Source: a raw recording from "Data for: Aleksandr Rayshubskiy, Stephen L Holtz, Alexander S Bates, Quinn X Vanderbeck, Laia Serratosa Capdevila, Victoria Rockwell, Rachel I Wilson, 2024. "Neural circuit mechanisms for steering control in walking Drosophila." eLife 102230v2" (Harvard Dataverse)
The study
The authors examine neural circuits for steering in walking Drosophila. This deposit holds 177 two-photon trials of the central complex, from four experimental and four control flies. File labels suggest GCaMP6f in E-PG compass neurons (60D05), with pump puffs (presumably ATP) meant to activate P-EN1 neurons through the ATP-gated channel P2X2.

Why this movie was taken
It is one control trial, inferred to carry the P2X2 transgene without a P-EN1 driver, for comparison with experimental flies. It was not chosen for what it shows. The fly is alive, inferred to be tethered on a ball; walking is not shown. Top: green is inferred GCaMP6f; magenta is the red detector, source unknown. Bottom: green dF/F of the same field, black-red-yellow-white for 0 to 1.0, relative to each pixel's 20th percentile. Inferred puffs: 6.6, 12.7, 19.4, 26.0, 33.2, 40.1, 47.2, 53.9 s; substance, dose and site unrecorded. 250 frames, 0.242 s each, 0 to 60.5 s. Each frame averages 3 volumes of 16 planes (nominal step 5 µm), so depths overlap. Spatially smoothed, no motion correction: brain movement can alter dF/F, and mottling in dim recordings is mostly noise. Neuropil unnamed; orientation and scale unknown.

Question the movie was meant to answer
Does the green signal change over the trial, where, and is any change related in time to the puffs?

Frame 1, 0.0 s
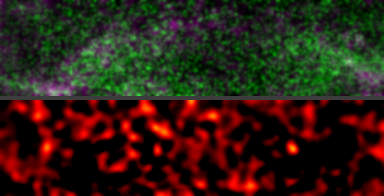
E-PG compass neurons, the cells inferred to carry GCaMP6f here, hold a fly's sense of heading. In other work their dendrites tile the ring-shaped ellipsoid body, and recurrent excitation with broad inhibition confines activity to a single bump there, with two copies in the protocerebral bridge (PMC10881393). P-EN1 neurons carry turning signals and feed back onto E-PGs with an offset, pushing the bump round as the fly turns. ATP puffed onto P-EN1 cells expressing P2X2 would let in cations, fire them and displace the bump. This fly presumably lacks the driver, so its P-EN1 cells should not respond directly. Fly taste neurons carrying undriven P2X2 ignored ATP (PMC7237442), so a puff-locked change here would point first to mechanical disturbance or a chance heading shift, then to leaky expression.

Before the first puff, the tissue gives only dim, diffuse GCaMP signal, somewhat stronger in two broad flanks with a darker stretch between. These are probably two sides of the ellipsoid body seen obliquely, since a matching dome in other flies of this deposit encloses the ring's dark hole; the lower ring is cropped away. No compact bump stands out, and dF/F is scattered across the field as expected from photon noise. The compass may still be active below detection or outside the field, so this frame gives a baseline without a readable heading.

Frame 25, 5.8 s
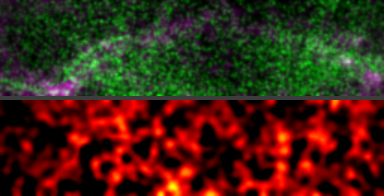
The E-PG population shows no sustained change in the last seconds before the first puff, though it may be fluctuating spontaneously. Compact dF/F patches appear in both flanks at about 1.0 s and again at 2.9 s, and a brighter pair of spots appears in the left flank alone at 5.1 s; each is broken up within a frame or two. By 5.8 s the strongest patch lies low between the flanks, and mottling again fills the field.

If the flanks are two sides of the ellipsoid body, a heading bump should light one place on the ring at a time, so simultaneous patches on opposite sides are not what a single bump predicts. A one-sided patch such as that at 5.1 s could be a weak bump, but it lasts too briefly to tell from noise: the clear bumps in another control fly last 0.5 to 2.7 s. The two flanks keep their arched outline and dim GCaMP signal throughout. Because no ATP has been delivered, brief patches like these define the spontaneous variation that any puff response must exceed.

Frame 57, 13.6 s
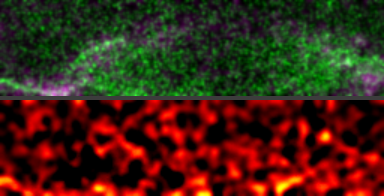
The E-PG population shows no sustained response to the first puff at 6.6 s, and 13.6 s, under a second after the second puff, looks much the same. The largest change comes at 10.0 s, more than 3 s after the puff, when dF/F rises for a single frame across both flanks and the tissue between. The left flank's average reaches about 0.45 against its usual 0.28 and the right flank's 0.43, then both are back to mottle by 10.2 s. A bump confined by broad inhibition should not light both sides of the ring together, so a brief global brightening, from depth or arousal, fits better than displacement.

A thin process running outward from the left flank also waxes and wanes. It is already bright at 6.3 s, before the puff, fades by 8.0 s, rises again around 8.5 to 9.5 s, nearly vanishes at 11.4 s and peaks at 12.4 s, before the second puff. So it does not follow the puffs. The tissue stays nearly still in plane through these changes. In other flies of this deposit a matching outward process brightens with the neighbouring flank, so it probably contains GCaMP-bearing neurites, and its fluctuations could be calcium as well as small shifts in depth.

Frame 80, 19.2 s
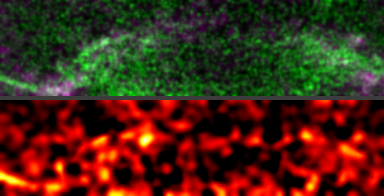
The E-PG population still shows no sustained response to the second puff: through 18.2 s, dF/F in both flanks keeps rearranging between frames without holding a bump. The left flank brightens broadly for one frame at 14.8 s, about 2 s after the puff, with its average near 0.42 and the right flank unchanged, and is back to baseline by 15.1 s. That size lies within the range already seen, and a single frame is short for an E-PG bump. The strongest patch, at 15.6 s, lies on the left flank's sharp upper rim and is gone from there by 16.5 s.

At 19.0 s a streak follows the left arch, and at 19.2 s patches still line it while weaker ones appear in the right flank. Between these two frames the whole field slides by roughly a third of the rim's thickness, so movement probably contributes. The outward process also brightens from 18.5 s. All this nominally precedes the third puff at 19.4 s, so it cannot be an ATP response if the timings hold.

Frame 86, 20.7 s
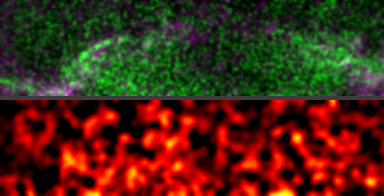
The E-PG population shows no clear response in the first 1.3 s after the third puff. The patches along the left arch, already present before the puff, break up rather than grow. The left flank's interior rises modestly at 19.9 s, falls back by 20.4 s and rises again at 20.7 s, with averages of 0.40 to 0.42 that match its earlier spontaneous rises. The right flank barely changes. In an experimental fly of this deposit, inferred to have P2X2 in P-EN1 cells, one side of the ring begins to light within about half a second of a puff and then reaches several times its baseline. Strong P-EN1 drive should therefore have shown by now; a weak effect could still be hidden by noise.

The tissue, displaced at 19.2 to 19.4 s, is back by 19.7 s, when the outward process also dims. The left rim patches fade over a similar period, so a brief tissue shift probably contributed to all three. Bright spots low between the flanks keep changing place at the cropped edge, so they do not track a moving heading signal.

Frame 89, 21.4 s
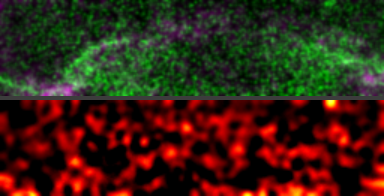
The E-PG population shows a brief, one-sided rise but still no sustained response to the third puff. At 20.9 s, about 1.5 s after the puff, dF/F patches in the left flank merge into a broader cluster beneath the arched rim. It shrinks to lower spots by 21.1 s, and that area is mostly dark by 21.4 s, when the flank average has fallen to about 0.19.

A short burst of calcium entry in neighbouring E-PG arbors is possible, and a one-sided rise is what a single bump on the ellipsoid body would give. However, the whole rise lasts about 0.7 s counting from 20.7 s, hardly exceeds earlier spontaneous ones and does not travel, so it cannot be called a bump.

The tissue hardly moves in plane over these frames, so sliding does not explain the rise; noise or a small change in depth remains possible. The outward process is only beginning to brighten as the flank darkens at 21.4 s, so the two do not rise together here.

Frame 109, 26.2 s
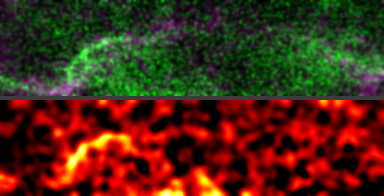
The left flank now shows the strongest coherent change so far, first in its interior and then along its rim. Through 25.8 s the population gave mostly shifting mottle, apart from a short right-flank cluster at 23.6 s. At 26.0 s, the frame that contains the fourth puff, patches of about 0.9 to 1.0 fill the lower left flank. By 26.2 s the interior has weakened, and dF/F of roughly 0.8 to 1.0 runs in one continuous band along the arched rim.

The raw GCaMP signal rises in the same places, so this is more than photon noise. The field has slid only slightly by 26.2 s, so in-plane movement alone does not explain these first two frames, though a shift in depth could. The interior rise may be E-PG calcium; the band is thin and follows the boundary, as a shift of that edge would.

Pressure from the puff could be the cause, but the rise shares a frame with the puff, so their order is unresolved. Calcium entry through leaky P2X2 remains possible, though undriven P2X2 gave no ATP response in fly taste neurons (PMC7237442). Patches between the flanks at the cropped edge brighten too.

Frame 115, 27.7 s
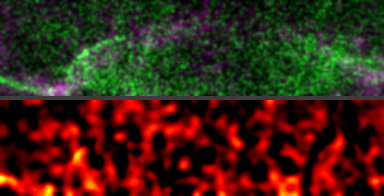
The whole tissue jumps just after the bright rim appears and slides back as it fades, which makes movement the main cause of the band. Between 26.2 and 26.5 s both flanks shift together toward the outer side of the arch, by roughly a third of the rim's thickness in both detectors. They creep back over the next second and are home by 27.7 s, when only a small spot of the band remains. Allowing for this sideways slip removes about half of the band's excess brightness; a change in depth, or some calcium in neurites along the rim, could supply the rest.

The flank interior meanwhile declines from its 26.0 s peak and is near baseline by 27.7 s, slowly enough for GCaMP6f to follow. The band neither travels along the rim nor spreads into the flank, as a moving compass bump should. The outward process dims around 26.7 s and is bright again by 27.5 s, so it does not simply follow the shift.

The jump comes within half a second of the fourth puff, so pressure from the pipette is plausible. The first two puffs moved the tissue little, and the jump near the third nominally began before it, so coincidence or the fly's own movement remains possible.

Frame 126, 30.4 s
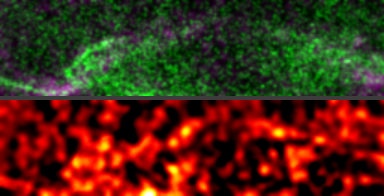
The left flank rises briefly and repeatedly after the band fades, and E-PG arbors may contribute. At 28.2 s, dF/F patches of about 0.6 to 0.8 fill its lower interior, and at 28.7 s they reach up toward the arch. By 28.9 to 29.9 s the flank is mostly back to mottle, and at 30.4 s it rises again, with the flank average near 0.44. Unlike the thin rim band, these rises involve the interior, where arbors would lie.

The right flank carries scattered patches, but its average hardly changes, so the rise is one-sided, as a single bump on the ring would be. The tissue stays within a small fraction of the rim's thickness during the rises, so sideways movement does not explain them; a shift in depth still could. Walking, not shown here, could also move the brain and change E-PG activity together.

No rise persists or travels, and each is no larger than those before the fourth puff. At about 2 and 4 s after that puff, they do not suggest direct P-EN1 drive.

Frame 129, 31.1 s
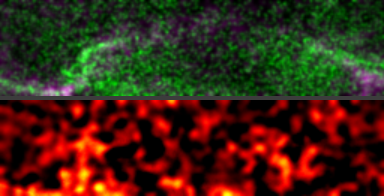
The E-PG population does not sustain the rise seen at 30.4 s. By 30.6 s the patches between the flanks have mostly broken up, while the left rim carries a compact streak of about 0.7. The streak gives way to a brighter spot slightly further up the arch at 30.9 s, then to a weaker column down the left flank at 31.1 s. That back-and-forth is not the steady travel expected of a compass bump.

At 31.1 s the raw left rim has become kinked, the right flank's outer border has sharpened into a line, and both sides have slipped together by about a tenth of the rim's thickness or slightly more, so some of this is movement. Patches in the right flank could reflect E-PG calcium, but its average does not exceed earlier mottle. No puff is due until 33.2 s, so these fluctuations need no fresh ATP.

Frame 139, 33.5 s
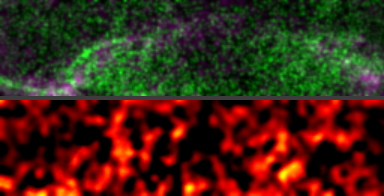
The left rim brightens again without a fresh puff, so the fly's own movement can produce such bands. A thin streak follows the arch at 31.6 s, reaches about 0.9 to 1.0 in dF/F at 31.8 s and is gone by 32.3 s, more than 5 s after the fourth puff and over a second before the next. The tissue slides toward the outer side of the arch between 31.1 and 31.6 s, in the same direction as at 26.5 s though less far, and allowing for this removes about half of the excess brightness.

E-PG arbors might contribute to a broader cluster inside the left flank at 33.0 s, but it nominally precedes the fifth puff and thins to a weak column by 33.5 s. A compact patch of about 0.8 lies low in the right flank at 33.5 s, continuing a weaker cluster there at 33.3 s, the frame that contains the puff. The flank's average reaches only about 0.34, no higher than it did before the first puff, so this cannot be separated from noise. The outward process, nearly dark from 32.3 s to 33.3 s, brightens again at 33.5 s with no in-plane shift.

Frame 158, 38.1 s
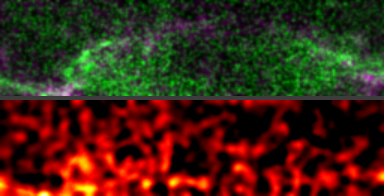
The E-PG population shows no prompt response to the fifth puff. The low right-flank patch is gone by 34.3 s, when dF/F is weak across both flanks, so a brief fluctuation or noise explains it better than lasting P-EN1 drive. Until 36.2 s, patches on and beneath the left arch only change place between frames.

The left flank then builds more slowly than before. From 36.4 s, more than 3 s after the puff, its average climbs from about 0.2 to nearly 0.4 and is still there at 38.1 s, with the rim brightest at 36.9 and 37.4 s. The tissue slips sideways as the rise begins, but afterwards stays nearly still while the flank remains raised, so movement does not explain all of it. Lasting well over a second, confined to one side and smooth enough for GCaMP6f, this is a better candidate for E-PG calcium than the single-frame rises. The outward process stays dim at 37.4 s and brightens only at 37.9 s.

The rise remains far weaker than the bumps seen in another control fly and does not travel. Its delay argues against direct puff activation.

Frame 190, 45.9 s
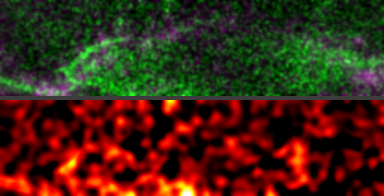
The left flank rises repeatedly around the sixth puff at 40.1 s, but the puff does not start it. The strongest rise precedes it: from 39.1 to 39.6 s, dF/F nears 1.0 along the lower arch and loops into the flank's foot, with the flank average near 0.45. It fades through the puff, and by 40.6 s the rim is dark. Sideways slip is small at 39.1 to 39.6 s and correcting for it barely changes the brightness, so E-PG calcium or a shift in depth is likelier than sliding.

The rim returns strongly at 41.3 s, 1.2 s after the puff, and the interior reaches similar levels at 42.0 and 42.5 s, all within the range seen before the puff. At 42.8 to 43.0 s a thin arc near 1.0 follows the whole arch, as the tissue jumps toward its outer side; allowing for the jump halves the excess. So this arc, like the one at 26.2 s, is mostly movement, and it comes nearly 3 s after the puff.

Both flanks are quiet by 44.7 s. At 45.9 s a moderate right-flank column accompanies a small left rim spot, but its average is not raised. The right flank stays near baseline throughout, so activity here is one-sided but neither holds nor travels as a bump should.

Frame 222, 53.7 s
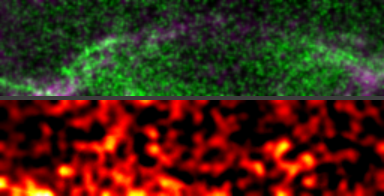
The left flank is active both before and after the seventh puff at 47.2 s, so the puff is not needed to start it. Its interior rises from 46.9 s, just before the puff, and its average stays near 0.41 until 47.6 s while the tissue slides back from a brief displacement. Rises return at 48.4 s, with a bright lower rim, and at 49.1 to 49.3 s across the interior, about 1.2 and 2 s after the puff. They are barely larger than the pre-puff rise, and the flank is dark by 49.8 s. Sustained P-EN1 drive would not leave such gaps. The right flank brightens modestly at 48.1 s, too little and too briefly to separate from noise.

The flank is then mostly quiet, with a thin weak arc along the arch at 51.0 s, until a larger rise at 53.2 to 53.5 s. Patches near 1.0 fill the lower flank, lifting its average from 0.18 at 53.0 s to nearly 0.5. The tissue moves most at 53.5 s, a frame after the rise begins, so E-PG calcium is plausible. By 53.7 s the left flank has weakened and a right-flank cluster of about 0.8 appears. All this nominally precedes the eighth puff at 53.9 s, so it is not evidence of an ATP response.

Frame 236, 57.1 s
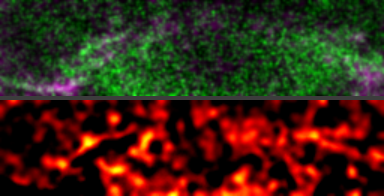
The left flank's E-PG arbors probably continue an episode that began before the eighth puff. Raised since 53.2 s apart from a partial dip at 53.7 s, the flank climbs again at 53.9 s. It peaks at 54.2 s, about 0.3 s after the puff, when dF/F of roughly 0.8 to 1.0 fills the lower interior toward the midline and the average reaches about 0.55, the highest yet. It is near baseline by 54.7 s, a fall that GCaMP6f could follow. The puff might have added to the peak, but it did not start the rise.

The tissue moves little from 53.7 to 54.4 s, so sideways slip is not the cause, though depth is not excluded. The rise is strongest toward the cropped edge and absent near the arch, as is a clear bump in another control fly, so this may be the upper margin of a bump centred lower on the ring. The right flank fades meanwhile, as a single bump would predict.

A smaller cluster toward the midline at 56.6 s gives way to scattered patches. At 56.9 s the tissue jumps toward the outer side of the arch by about a third of the rim's thickness and stays there at 57.1 s, which explains the thin streak along the rim and the changed arch.

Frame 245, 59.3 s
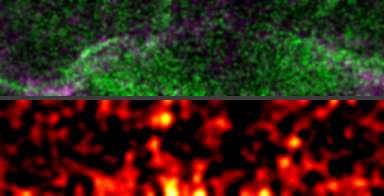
The E-PG population shows no stable heading bump and no lasting effect of the eighth puff. A compact interior patch of about 0.8 appears low in the left flank at 57.8 s and is mostly gone by 58.3 s. A weaker band forms closer to the midline at 58.6 s, and by 59.3 s the strongest patches, near 1.0, lie there at the cropped edge. This could suggest activity shifting toward the midline along the ring, but the quiet gap and the mottle between make steady bump travel unproven. The right flank stays near baseline.

The tissue stays displaced toward the outer side of the arch until about 58.8 s and returns by 59.3 s. The left rim and the outward process are among their dimmest of the trial during much of this time, whereas a displacement in the same direction at 26.5 s came with a bright rim. Depth or calcium must therefore also set rim brightness.

At 59.3 s, a spot of about 0.9 lies above the arch in dim tissue, so compact strength alone is poor evidence of E-PG firing.

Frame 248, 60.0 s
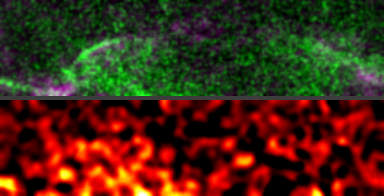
The left flank's E-PG arbors are probably rising together as the trial closes, about 6 s after the last puff. The flank average climbs in steps from 0.35 at 59.3 to 59.5 s, to 0.41 at 59.8 s and 0.48 at 60.0 s. At 59.8 s the strongest patches, near 1.0, lie low in the flank, and by 60.0 s dF/F spreads through most of the interior up toward the arch. Raw GCaMP signal also brightens at the flank's base, so this is more than photon noise.

The right flank holds only moderate patches and its average falls slightly, so the rise is one-sided, as a single bump on the ring would be. The tissue moves little in plane over these frames, so sliding is not the cause. The outward process brightens somewhat and the left rim changes from broken to smooth, so a shift in imaged depth could still contribute.

The brightest patches now lie farther from the midline than at 59.3 s, so there is no steady shift in one direction. This rise reaches nearly the size of the 54.2 s peak without any puff near it, which again argues that such rises are spontaneous. The GCaMP signal fluctuates mainly in the left flank, without a reproducible link to the puffs.

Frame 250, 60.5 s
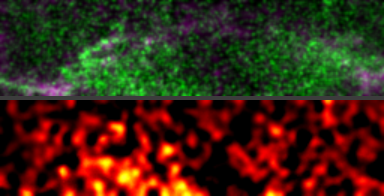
The left flank's E-PG arbors are probably still active as the recording ends. The rise that has been building since 59.3 s has now lasted about 1.2 s: by 60.3 s dF/F has weakened under the arch but stays raised low in the flank, and at 60.5 s interior patches again reach about 0.9. A rise this long in one region is unlike frame-to-frame noise, and GCaMP6f could easily follow it.

The outward process fades by 60.5 s while the interior stays high, and the tissue stays nearly still in plane, which weakens the case for one shift raising both. A change in depth is not excluded, since the raw rim goes from a smooth line to a frayed, partly doubled one. The right flank has only moderate streaks.

A one-sided rise lasting over a second, strongest toward the cropped edge, is what the upper margin of a single ellipsoid-body bump would look like, but it is weaker than clear bumps in another control fly and does not travel. More than 6 s after the last puff, it is best treated as spontaneous activity, and the recording stops before it resolves.

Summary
E-PG compass neurons, inferred to carry GCaMP6f here, hold heading as an activity bump that, in other work, P-EN1 neurons push round as the fly turns. This control presumably lacks the P-EN1 driver, so ATP should not drive that route. The two dim flanks are probably opposite sides of the ellipsoid body, cropped below, where one bump rather than a matched pair is expected. No bump clearly held or travelled, unlike in another control fly, where one side of the ring repeatedly brightened for 0.5 to 2.7 s. Thin bands on the left rim at 26.2 to 27.5, 31.6 to 31.8 and 42.8 to 43.2 s came as the whole tissue slid by up to about a third of the rim's thickness; correcting for this halved their excess. Broader rises inside the left flank, notably at 36.4 to 38.4, 39.1 to 39.6, 53.2 to 54.2 and 59.3 to 60.5 s, are mostly not explained by sliding. They are strongest toward the cropped edge and probably include E-PG calcium, perhaps the margin of a bump centred outside the field. The last was unresolved at the end.

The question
Green signal does change, mostly in the left flank's interior and rim and in a thin process running outward from it, much less in the right flank. I found no reproducible link to the puffs. Across eight puffs, the left flank's average changed by -0.12 to +0.12 in the first second, with no consistent sign, whereas the same kind of measure showed rises of 0.2 to 0.8 after every puff in an experimental fly. The right flank rose by only 0.03 on average, too little to trust among many comparisons. The 54.2 s peak followed a puff by 0.3 s, but that rise began at 53.2 s, before it. The 26.0 s rise shared a frame with a puff, and the tissue jump that followed could be mechanical, but similar jumps and rises came without puffs. Noise, depth shifts, cropping and inferred puff times could hide a small response, and one control trial cannot show how experimental flies differ as a group.

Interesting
1. The left flank fluctuates more than the right, and its average rose from about 0.25 in the first 12 s to 0.35 at 36 to 48 s, while the right fell slightly. This could mean a heading bump resting on one side, changing arousal, or a tilted brain drifting in depth. Confidence: high for the asymmetry, low for its cause. Test: register the volumes to a calcium-independent label in the same cells and image the whole ring.

2. The outward process brightens repeatedly, largely independently of sideways movement and of the puffs. A matching process in two other flies rises with the adjacent flank (r = 0.7 to 0.9), so it probably holds GCaMP-bearing neurites, perhaps E-PG fibres leaving the ring; here the link to the flank is weak (r about 0.3). Confidence: moderate that it is neurite, low that its changes are calcium. Test: trace it with sparse labelling and compare with calcium-insensitive GFP while filming movement.

3. Left-flank rises last from one frame to about 2 s. The longer ones could be E-PG firing during walking or turning. Confidence: moderate for calcium, low for heading. Test: record ball motion alongside brighter, motion-corrected imaging of the whole ellipsoid body, with vehicle puffs and no-puff trials.

